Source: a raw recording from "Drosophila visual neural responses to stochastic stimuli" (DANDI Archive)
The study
The authors altered ion channel expression in single neuron types of the fruit fly motion-detection circuit, to ask how the timing of excitatory and inhibitory inputs sets the speed tuning of motion detection. Mi1 neurons of the medulla give excitatory input to T4, the direction-selective cells for moving light edges.

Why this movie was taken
It is one of many recordings of Mi1, made in control flies and in flies expressing the bacterial sodium channel NaChBac in Mi1. This living female fly has NaChBac. The single panel shows two-photon fluorescence (930 nm excitation) of GCaMP6f in Mi1 in the optic lobe, brighter when calcium rises. Visual stimuli were used in the session, but what was shown during this clip, and when, is not stored. The clip is an excerpt (raw frames 2845-3624 of 10105), 195 frames over 59.69 s, about 0.31 s apart. Each averages 4 raw frames, so faster changes are blurred. Times assume 13 Hz; the series header says 3 Hz, taken to be an error. Frames appear already motion-corrected, so jumps or black margins may remain. Smoothing is 1 px, contrast fixed, bleaching uncorrected. Stripes or uniform flicker are probably stray stimulus light. Scale is not recorded; the picture may be rotated or mirrored. The clip may be uneventful.

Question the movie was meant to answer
How does calcium in NaChBac-expressing Mi1 neurons vary over time and across the field during a visual stimulation session?

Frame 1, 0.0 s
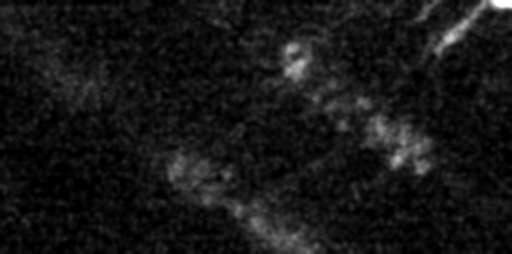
Mi1 neurons are columnar cells of the medulla, roughly one per visual column. They receive lamina input, chiefly through L1, depolarise when light increases at their point in space, and pass graded cholinergic excitation to T4 dendrites in layer M10. From other work, each Mi1 arborises in M1, M5 and M9-10. The two roughly parallel bands here are therefore probably two of these arbor levels across neighbouring columns. The saturated structure at the edge of the field, with a neurite leading inward, is probably a cell body in the medulla cortex, though an M1 arbor is possible. The nearer band would be M1 or M5 and the farther one M9-10, where T4 is contacted.

NaChBac is a voltage-gated sodium channel that inactivates slowly and often gives neurons plateau-like depolarisations, so it could amplify or prolong Mi1 responses. It can also backfire: in Kenyon cells it lowers excitability (PMC12487611).

One Mi1 cell may be caught in a calcium rise. The far end of the clumped stretch, the neurite by the presumed cell body and the stretch of farther band at the end of a faint axon are all bright, as parts of one neuron would be. The compact cluster is also bright, while arbors beside it are dim. A single frame cannot yet separate activity from uneven GCaMP expression.

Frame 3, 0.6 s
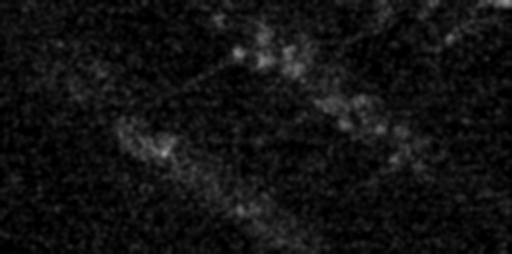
One Mi1 cell loses calcium while a neighbouring one gains it. The far end of the clumped stretch, the neurite by the presumed cell body and the stretch of farther band on the same axon line all fade together, roughly half-way by 0.3 s and almost completely by 0.6 s. A common decline in parts so widely separated is what repolarisation of a single neuron should produce, at a speed GCaMP6f can follow.

Meanwhile bouton-like swellings beside the compact cluster brighten, and so does a stretch of the farther band. A thin process appears between these two, running from the outermost swelling to the brightened stretch. It is probably the Mi1 axon crossing the medulla between its arbor levels, lit by the same calcium rise, and it supports the layered reading.

A change of depth could also bring one cell in and take another out, so two steps do not settle the cause. Against it, the remaining landmarks stay in place and only the cells' brightness changes.

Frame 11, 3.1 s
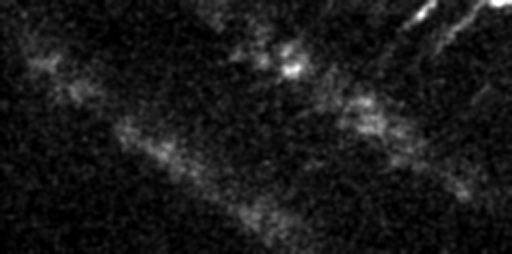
Individual Mi1 cells rise and fall in calcium at different times, rather than the population acting as one. At 1.2 s the end of the clumped stretch nearer the cluster is bright together with the second neurite at the cortex side and a stretch of the farther band; all three dim by 1.8 s. At 2.2 s the cluster and the branched swelling beside it peak, with their stretches of the farther band, while the clumped stretch is at its dimmest. By 2.8 s this has reversed, and at 3.1 s most visible cells are bright at once.

The parts that change together are a neurite, an arbor in each band and the axon line between them. Depolarisation spreads through a whole Mi1 almost at once at this frame rate, so whole-cell brightening is the expected result. The presumed cell body and its neurite keep their own rhythm, bright at 1.8 to 2.2 s and dim at 2.5 s.

Neighbouring columns see different points in space, so a patterned or flickering stimulus could drive them separately. Self-generated depolarisation through NaChBac could do so too, and nothing here separates the two.

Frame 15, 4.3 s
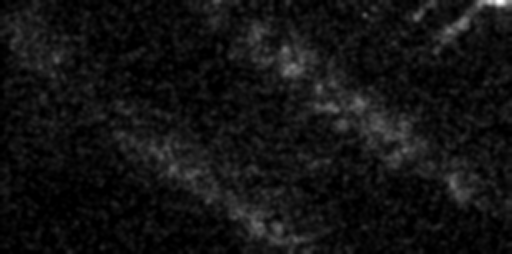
The Mi1 cells that were bright together at 3.1 s lose calcium separately over the next second. The cell with the near end of the clumped stretch falls step by step, its neurite and nearer arbor both back to an ordinary level by 4.0 s. Repolarisation after strong excitation, reported with GCaMP6f's short lag, fits this.

Two other cells are still being excited. At 3.7 s a round swelling below the nearer band stands out together with the arbor beside it and a stretch of the farther band, so this is probably one more Mi1 brightening at both levels. At 4.0 s the compact cluster returns with nearly its 3.1 s shape before dimming again at 4.3 s, when an arbor beyond the clumped stretch is bright instead.

An arbor that comes back with the same swellings in the same places fits renewed calcium in one cell. The population therefore desynchronises rather than simply switching off, and no shared plateau follows the 3.1 s peak.

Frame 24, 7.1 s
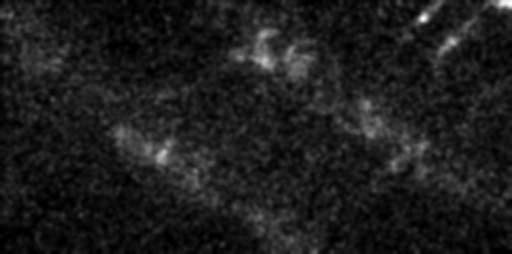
Several neighbouring Mi1 cells have separate calcium rises in this interval. First, at 4.9 s, the cell at the far end of the clumped stretch brightens in its neurite, its nearer arbor and its stretch of the farther band, while the compact cluster is dim. The cluster's cell follows, peaking at 5.5 s and again at 6.8 s, about 1.3 s apart, with a trough at 6.2 s. The branched swelling beside it also peaks at 5.5 s but next at 7.1 s, when the cluster is already falling.

The branched swelling and the cluster each pair with a different, adjoining stretch of the farther band. At 7.1 s the stretch matching the branched swelling is the brighter one. A faint axon running from the branched swelling helps to assign it. Each cell thus delivers its own calcium signal to the presumed T4 level.

The offset between immediate neighbours argues against one stimulus flicker driving all columns together. Local light changes, or intrinsic depolarisation with NaChBac present, would both allow it.

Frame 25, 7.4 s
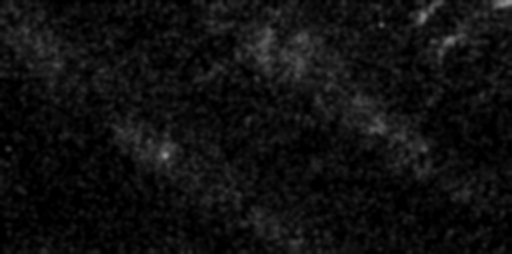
Almost all the visible Mi1 cells dim at once, which so far is unusual. Within one 0.3 s step the compact cluster, the branched swelling and both ends of the clumped stretch each lose about 40 to 50% of their signal, and the farther band and the presumed cell body dim with them. GCaMP6f can fall substantially in this time, so a shared repolarisation, for example after a light decrease over the whole field, is possible.

The dark background outside the bands falls too, which calcium in Mi1 should not cause. Part of this step is therefore probably less light collected or a small displacement, not physiology. The cells do not reach the same level: the branched swelling and its neurite-like spot in the farther band still hold a little above their usual signal, as expected if that cell started from a strong peak at 7.1 s.

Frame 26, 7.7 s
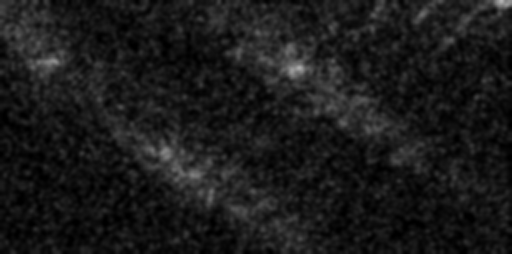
The compact cluster's Mi1 regains calcium, while its neighbours mostly do not. The cluster's nearer arbor recovers nearly all it lost at 7.4 s, and its stretch of the farther band, probably the M9-10 level that contacts T4, goes from very dim to one of the brightest regions. The branched swelling right beside the cluster stays at its 7.4 s level, and both ends of the clumped stretch gain only a little.

A second spot lights up at the farther band's distant end, belonging to columns whose nearer arbors lie mostly outside the field. An arbor between the cluster and the clumped stretch also brightens.

A selective return, cell by cell, shows that the drop at 7.4 s did not silence the population for long. It fits individual depolarisations resuming at different moments. Some background signal has also returned, so the smallest gains may not be calcium.

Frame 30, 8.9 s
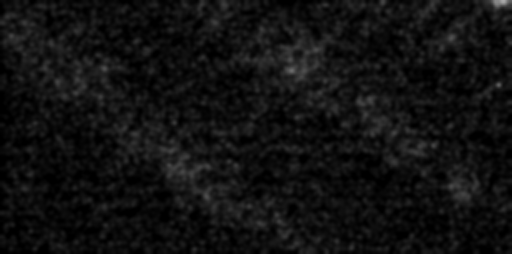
Mi1 cells take turns and then fall quiet together. At 8.0 s the cluster's cell peaks in both bands, and the near end of the clumped stretch brightens with its neurite. At 8.3 s the cluster has dropped, while a round swelling, its neighbouring arbor and the patch of farther band that brightens with them stand out as another cell's event. At 8.6 s the brightest arbor lies beyond the clumped stretch, and it is still raised at 8.9 s when nearly everything else is dim.

The order happens to run along the nearer band, so an edge crossing the fly's view could excite the columns in sequence. Three steps are too few to establish travel, and separate events falling in that order by chance would look the same.

The presumed cell body dims with its neurite by 8.6 s. The general low at 8.9 s shows Mi1 calcium can return close to its minimum within about a second, which leaves no sign here of a prolonged plateau from NaChBac.

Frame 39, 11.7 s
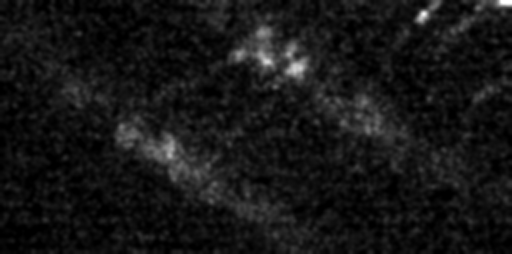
Different Mi1 cells account for the repeated brightenings at the cluster end of the nearer band. At 9.2 s it is the branched swelling and its stretch of the farther band that are bright, with the compact cluster dim. At 9.5 s the far end of the clumped stretch and its neurite peak. By 10.2 s the compact cluster's own cell has risen, together with the near end of the clumped stretch. At 10.8 s the branched swelling is up again while the cluster is near its minimum.

Swellings that appear without their neighbours are thus arbors of separate cells with separate calcium, rather than one arbor partly resolved. Their stretches of the farther band change with them each time, which supports two arbor levels of the same cell.

Nearly all cells are low at 11.1 s. At 11.7 s the branched swelling has a strong rise, the cluster a moderate one and the neurite of the near-clump cell is bright, so three cells happen to be active together. A shared light increase could align them, but stimulus timing is unknown.

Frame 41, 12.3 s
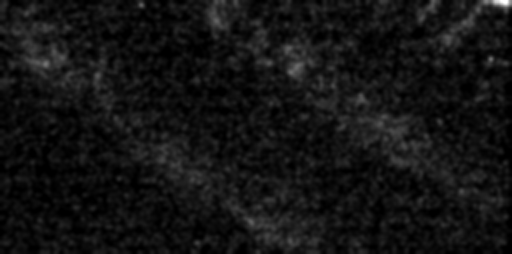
Two adjacent Mi1 cells lose calcium one after the other. The branched swelling, at its peak at 11.7 s, has dropped back to an ordinary level by 12.0 s, together with its stretch of the farther band. The compact cluster holds its signal through 12.0 s, with its farther arbor still raised, and falls only by 12.3 s. The half-step between neighbours shows that each cell repolarises on its own schedule, even when both have been active at the same time.

Other cells differ again: the presumed cell body at the cortex side is bright at 12.0 s, and a patch at the distant end of the farther band is raised in both frames, outlasting the cluster. By 12.3 s most cells are dim.

The fall of a full event takes one or two frames, about as fast as GCaMP6f reports, so neither cell shows the prolonged calcium NaChBac might produce.

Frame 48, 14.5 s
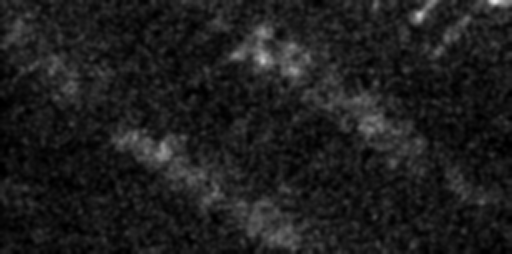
Mi1 cells recover one by one from the quiet at 12.6 s, when almost all are near their minimum. The compact cluster's cell rises first, at 12.9 s, in both bands. At 13.5 s it has dropped again, while the cells at both ends of the clumped stretch brighten with their neurites and the presumed cell body. At 13.8 s the cluster has a second rise, 0.9 s after the first, and the round swelling below the nearer band is bright too.

After a brief dip at 14.2 s, the branched swelling goes from one of its lowest levels to nearly its highest in one 0.3 s step, and its stretch of the farther band rises equally. The near-clump cell brightens in the same step in its neurite and both arbors.

Such a fast rise along the full length of a cell is what depolarisation should give. That two cells jump together while the cluster rises less could reflect light shared by some columns, or coincidence.

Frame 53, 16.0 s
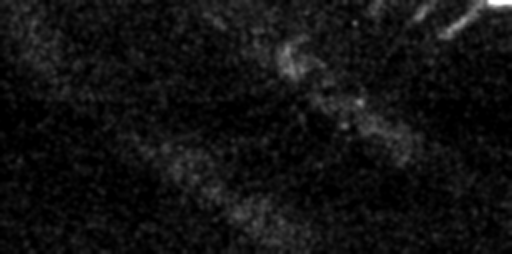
One Mi1 cell loses calcium over about a second while a neighbour is being excited. The branched swelling fades in steps from 14.5 to 15.4 s, and its stretch of the farther band follows the same course, so this is a decline of the whole cell. It is slower than several earlier falls, which took one or two frames, so its depolarisation probably tapered off rather than ending at once. The near-clump cell declines alongside it.

In the same second the far-clump cell does the opposite: its nearer arbor peaks at 14.8 to 15.1 s and its neurite at 15.1 s, then both drop. The arbors between cluster and clumped stretch have a brief rise at 14.8 s. The compact cluster changes least, staying moderately bright through 15.1 s.

By 16.0 s most arbors are dim and the presumed cell body is bright with little signal in its cell's arbors, so it is an imperfect guide to what the terminals are doing. A tapering decline is compatible with slow NaChBac inactivation, but equally with fading light.

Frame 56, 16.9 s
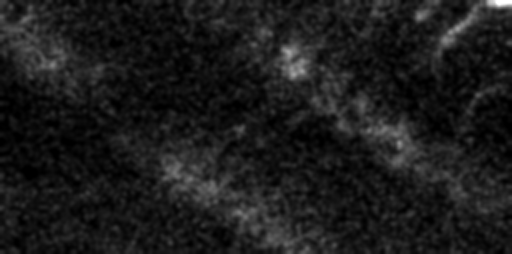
Most Mi1 cells go from quiet to raised calcium in about half a second, though not in unison. At 16.3 s nearly all are low; the branched swelling is the main exception and rises a little further at 16.6 s. At 16.9 s the far-clump cell is bright in its neurite, its nearer arbor and its stretch of the farther band, the compact cluster is bright at both levels, and the arbor beyond the clumped stretch and the farther band's distant end are raised too. The branched swelling has by then dimmed.

A thin curved fibre between the cortex and the nearer band also becomes visible, probably the neurite of another Mi1 sharing in the rise.

Broad excitation of many columns, as a light increase over much of the field would produce, is a plausible cause. But the dark background brightens in the same frame, so stray light or detection adds to the general increase. The opposite behaviour of the branched swelling is the safer evidence, showing that single cells still differ.

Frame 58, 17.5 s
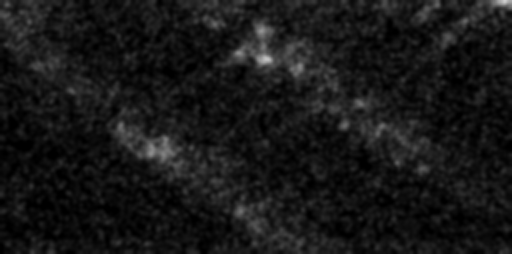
The Mi1 with the branched swelling has another calcium rise as its neighbours quieten. Its nearer arbor and its stretch of the farther band both brighten at 17.2 s and again at 17.5 s, when the swelling shows three distinct lobes. Rising together in both steps, the two levels show no delay that would suggest slow spread; from other work depolarisation should cross a Mi1 in milliseconds, far below one frame.

The compact cluster, bright at 16.9 s, drops at 17.2 s and stays low. The far-clump cell's neurite is still bright at 17.2 s, after its nearer arbor has dropped, and dims by 17.5 s. The curved fibre also fades. The broad brightening at 16.9 s was therefore short, and what follows is again one cell active beside inactive ones.

The brightest stretch of the farther band moves only because a different cell, ending on a neighbouring stretch, is now the active one. Calcium need not pass between columns.

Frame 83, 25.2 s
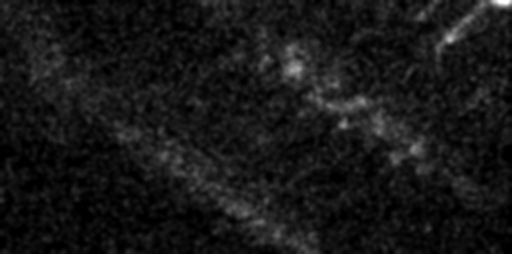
Mi1 cells keep having brief, separate calcium rises, without a lasting population-wide increase. The compact cluster's cell peaks at 17.8, 20.0, 21.2, 23.4 and 24.6 s, and the branched swelling at 17.5, 20.6, 22.8 and 23.7 to 24.0 s. Each event lasts about one to three frames, and the two neighbours mostly alternate. At 20.0 s the cluster is strong while the branched swelling is dim; at 22.8 s it is the other way round. Each brings its own stretch of the farther band with it.

Nearly all the cells are quiet together at 19.1 to 19.4 s, the clearest shared low of these eight seconds. A common light decrease could explain that, though single cells resume at different times afterwards.

At 25.2 s the thin curved branch and separate varicosity resolved in the nearer band belong to one cell, since a stretch of the farther band is also up, and the far-clump cell's neurite is bright. These are two further active cells, while the cluster and branched swelling are near their average.

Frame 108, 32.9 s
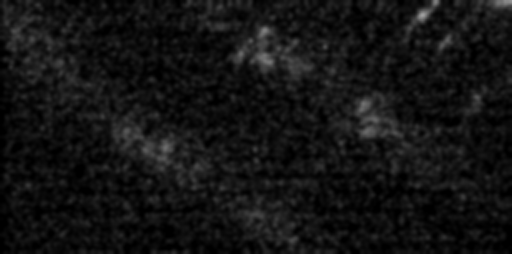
The compact cluster's Mi1 fluctuates every second or two, rather than slowly dimming and recovering. It brightens at 26.8, 28.0, 29.2 and 30.2 s, with lows between, for example at 27.4 and 29.8 s, keeping its place. From 28.0 to 30.2 s its stretch of the farther band rises with each peak, so this is calcium in the whole cell, fast enough to need several separate depolarisations.

Other cells join some of these moments but not all. The branched swelling is very bright at 28.0 s and strong at 29.2 s, when the cluster peaks too. The near-clump cell has its own large event at 30.2 to 30.5 s with its neurite. Nearly every cell is then low at 31.1 to 31.4 s.

Activity returns in turn: the far-clump cell at 31.7 s, the branched swelling at 32.0 s, the cluster at 32.3 s and the near-clump cell at 32.6 s. By 32.9 s the branched swelling and near-clump arbor remain distinct, and the presumed cell body is dim along with its own cell. No plateau longer than about a second appears.

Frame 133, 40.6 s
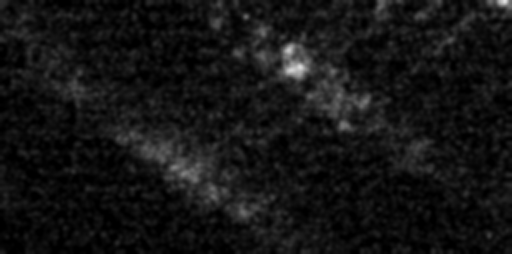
Mi1 cells again show short, separate calcium events, some of them among the strongest so far. The compact cluster does not climb steadily: it is raised at 34.8 and 37.8 s, close to its minimum at 38.8 s, very bright at 39.1 s, low at 40.0 s and bright once more at 40.6 s. Its swelling pattern is the same each time, so one cell is being excited repeatedly. A slow rise need not be invoked, nor sustained drive through NaChBac.

The far-clump cell peaks at 33.5, 36.9 and 38.2 s in its neurite and both arbors. The near-clump cell peaks at 36.3 and 38.2 s. Then at 40.0 s, while the cluster and branched swelling are dim, it has its largest event yet, in its neurite and nearer arbor, with its stretch of the farther band raised as well; much of this is gone by 40.6 s.

At 40.6 s the arbors between cluster and clumped stretch brighten with the cluster. The neurites at the cortex side are then faint because their own cells are quiet. At 39.4 s the branched swelling is bright, so each frame has a different set of active columns.

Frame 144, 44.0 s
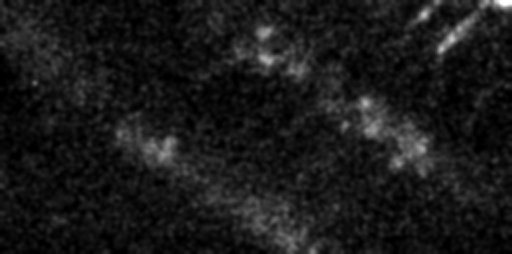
The compact cluster's Mi1 goes through repeated short calcium rises, and its neighbours fill the gaps. The cluster is bright at 41.5 s, low at 41.8 to 42.5 s, bright at 42.8 s with nearly its 40.6 s ring of swellings, low at 43.1 s and partly up again at 43.4 s. Its farther arbor peaks at 42.8 and 43.4 s too. In the gap at 42.2 s the near-clump cell is bright in its neurite and its nearer arbor, with a smaller rise at the farther level, which rules out a frame-wide loss of signal as the cause of the cluster's low.

At 44.0 s three cells rise together: both clump cells, in neurites and both arbors, and the branched swelling with its stretch of the farther band. The cluster is then below average. The far-clump cell reaches about its strongest level of the recording so far.

Such partial coincidence suggests that some neighbouring columns share an input, perhaps a bright patch of the stimulus, while the cluster's column does not. It could also be chance among cells that each fire every couple of seconds. Nothing stays high for long.

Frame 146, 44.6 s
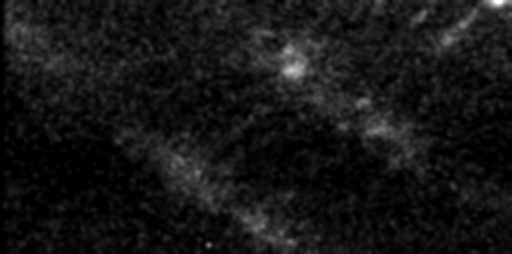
Activity passes from three Mi1 cells to the compact cluster's cell, as the first lose calcium and the second gains it. By 44.3 s the cluster's nearer arbor has risen by about three quarters and its stretch of the farther band has brightened too; both remain raised at 44.6 s. The branched swelling and its farther arbor fall in the same two steps, and so do both clump cells. The signal in the farther band therefore shifts to an adjoining stretch because a different cell is active, not because calcium moves along the band.

The far-clump cell's neurite is still at its brightest at 44.3 s, when its nearer arbor has already fallen by about a quarter, and drops at 44.6 s. Calcium may clear more slowly from the neurite than from the fine arbor, although one event cannot show that.

A registration margin at 44.6 s shows the tissue was displaced a little sideways, but that would not raise one cell while lowering its neighbours at both levels. A stimulus moving across the view could give this handover, as could independent events.

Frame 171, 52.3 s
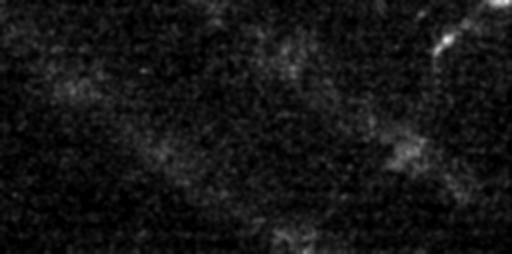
Several Mi1 cells happen to rise together at 48.6 s, but the event is abrupt and not shared by all. After a general low at 48.0 s, when both neurites are faint, the near-clump cell jumps between 48.3 and 48.6 s in its neurite and both arbors. The branched swelling and its farther arbor peak at the same moment and the far-clump cell rises moderately, while the compact cluster stays near average. By 49.2 to 49.5 s nearly all are quiet again. A light increase over some of the columns fits this, with no plateau following.

Before that, cells had alternated: the cluster peaks at 46.2 and 47.4 s, and the near-clump cell at 45.8 and 46.8 to 47.1 s.

Afterwards one further cell has a strong event at 51.1 to 51.4 s. The arbors between cluster and clumped stretch, the separate varicosity below them and a stretch of the farther band all brighten, while both clump cells' neurites are faint. At 52.3 s it is the turn of the far-clump cell, in its bent neurite and both arbors. The neurites appear and fade with their own cells' calcium, so they do not report a changed plane.

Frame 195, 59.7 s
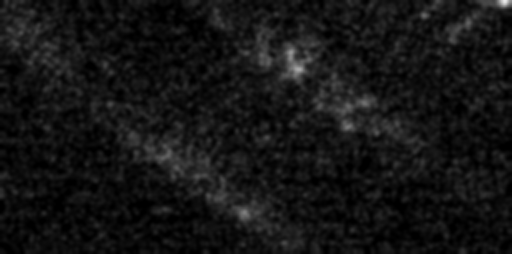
Mi1 cells keep having separate, short calcium rises until a brief general low near the end. The compact cluster's cell is bright at 53.5 to 53.8 s, falls at 54.2 s, has smaller rises at 54.8, 56.0 and 56.9 to 57.2 s, and recovers at 58.5 s, so it is repeatedly rather than continuously active. The near-clump cell's neurite joins it strongly at 53.5 s.

At 57.5 s every cell dims together, to the lowest level of the minute for the field as a whole; the two arbor levels, the neurites and the presumed cell body all drop, and most arbors are still low at 57.8 s. A shared loss of excitation, as after a light decrease, could do this. The dark background falls in the same frame, so lost light or a displacement probably contributes.

The cells then resume: the cluster and both clump cells by 58.5 s, and at 59.7 s the varicosity below the nearer band with its stretch of the farther band, while the cluster is moderate. Even after a minute, no Mi1 here has held its calcium high for more than about a second.

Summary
Mi1 neurons carry light-increase signals through the medulla, column by column, and excite T4. The two bands are two arbor levels of these cells, joined by thin axons, with neurites entering from the cortex side; the farther band is probably M9-10, where T4 is contacted.

Across the minute each Mi1 brightens and dims as a whole: a neurite, its nearer arbor, its axon and its farther arbor rise and fall together. Where it can be traced, a neurite follows its own nearer arbor closely (correlation 0.82-0.88) and the two arbor levels follow each other (0.69-0.87), while nearer arbors of neighbouring cells are only weakly related (about 0.1-0.4). A cell typically peaks every 1.5-2.3 s, each event lasting roughly 0.6-0.9 s. Strong examples are the far-clump cell at 0.0 and 44.0 s, the branched swelling at 7.1 and 14.5 s, the near-clump cell at 40.0 s and the cell between cluster and clump at 51.1 s. Many cells coincide at 3.1 and 16.9 s, and all dim at 7.4 and 57.5 s, when the background dims too.

Movement is a minor factor. Sideways displacement is small, the cluster keeps its shape whenever it is bright, and one cell's brightness is almost unpredictable from the others', which a single shifting plane would not allow.

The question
The movie answers this well for timing and place. Calcium in NaChBac-expressing Mi1 varies cell by cell, over fractions of a second to about a second, largely independently between neighbouring columns and almost simultaneously along each cell. There is no sustained, population-wide rise and little change in mean level over the minute.

It does not show the cause. Local light changes in a stochastic stimulus would drive columns separately, and the short rises suit Mi1's fast, biphasic response to light (PMC13211874). NaChBac could instead generate the events, since it commonly gives neurons plateau-like depolarisations longer than 0.1 s, although in Kenyon cells it lowers excitability (PMC12487611). Among the other clips compared, the two further NaChBac flies also flicker strongly and fast, and single whole cells can be traced in one of them. Three control flies show weaker fast changes, two of them with slow waves shared by many cells. This hints at a NaChBac effect, but the stimuli may have differed.

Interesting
1. Immediate neighbours, such as the cluster and the branched swelling, often alternate (20.0 and 22.8 s). This may be local light or self-generated NaChBac events. Confident that they are separate, unsure of the cause. Record the same flies in darkness and during a repeated noise sequence: light-driven events should recur at the same moments.

2. Fast flicker is about 33-43% of the mean signal in three NaChBac flies and 13-23% in three controls. NaChBac may make Mi1 more pulsatile, which would change the timing of excitation to T4. Low to moderate confidence, with few flies and unknown stimuli. Show both genotypes one stimulus and record Mi1 voltage.

3. A neurite can stay bright after its arbor has dimmed (17.2 and 44.3 s). Calcium may clear more slowly from the thicker neurite, though scan timing could contribute slightly. Moderately sure of the lag, less of the reason. Image single Mi1 cells at 100 Hz or faster.

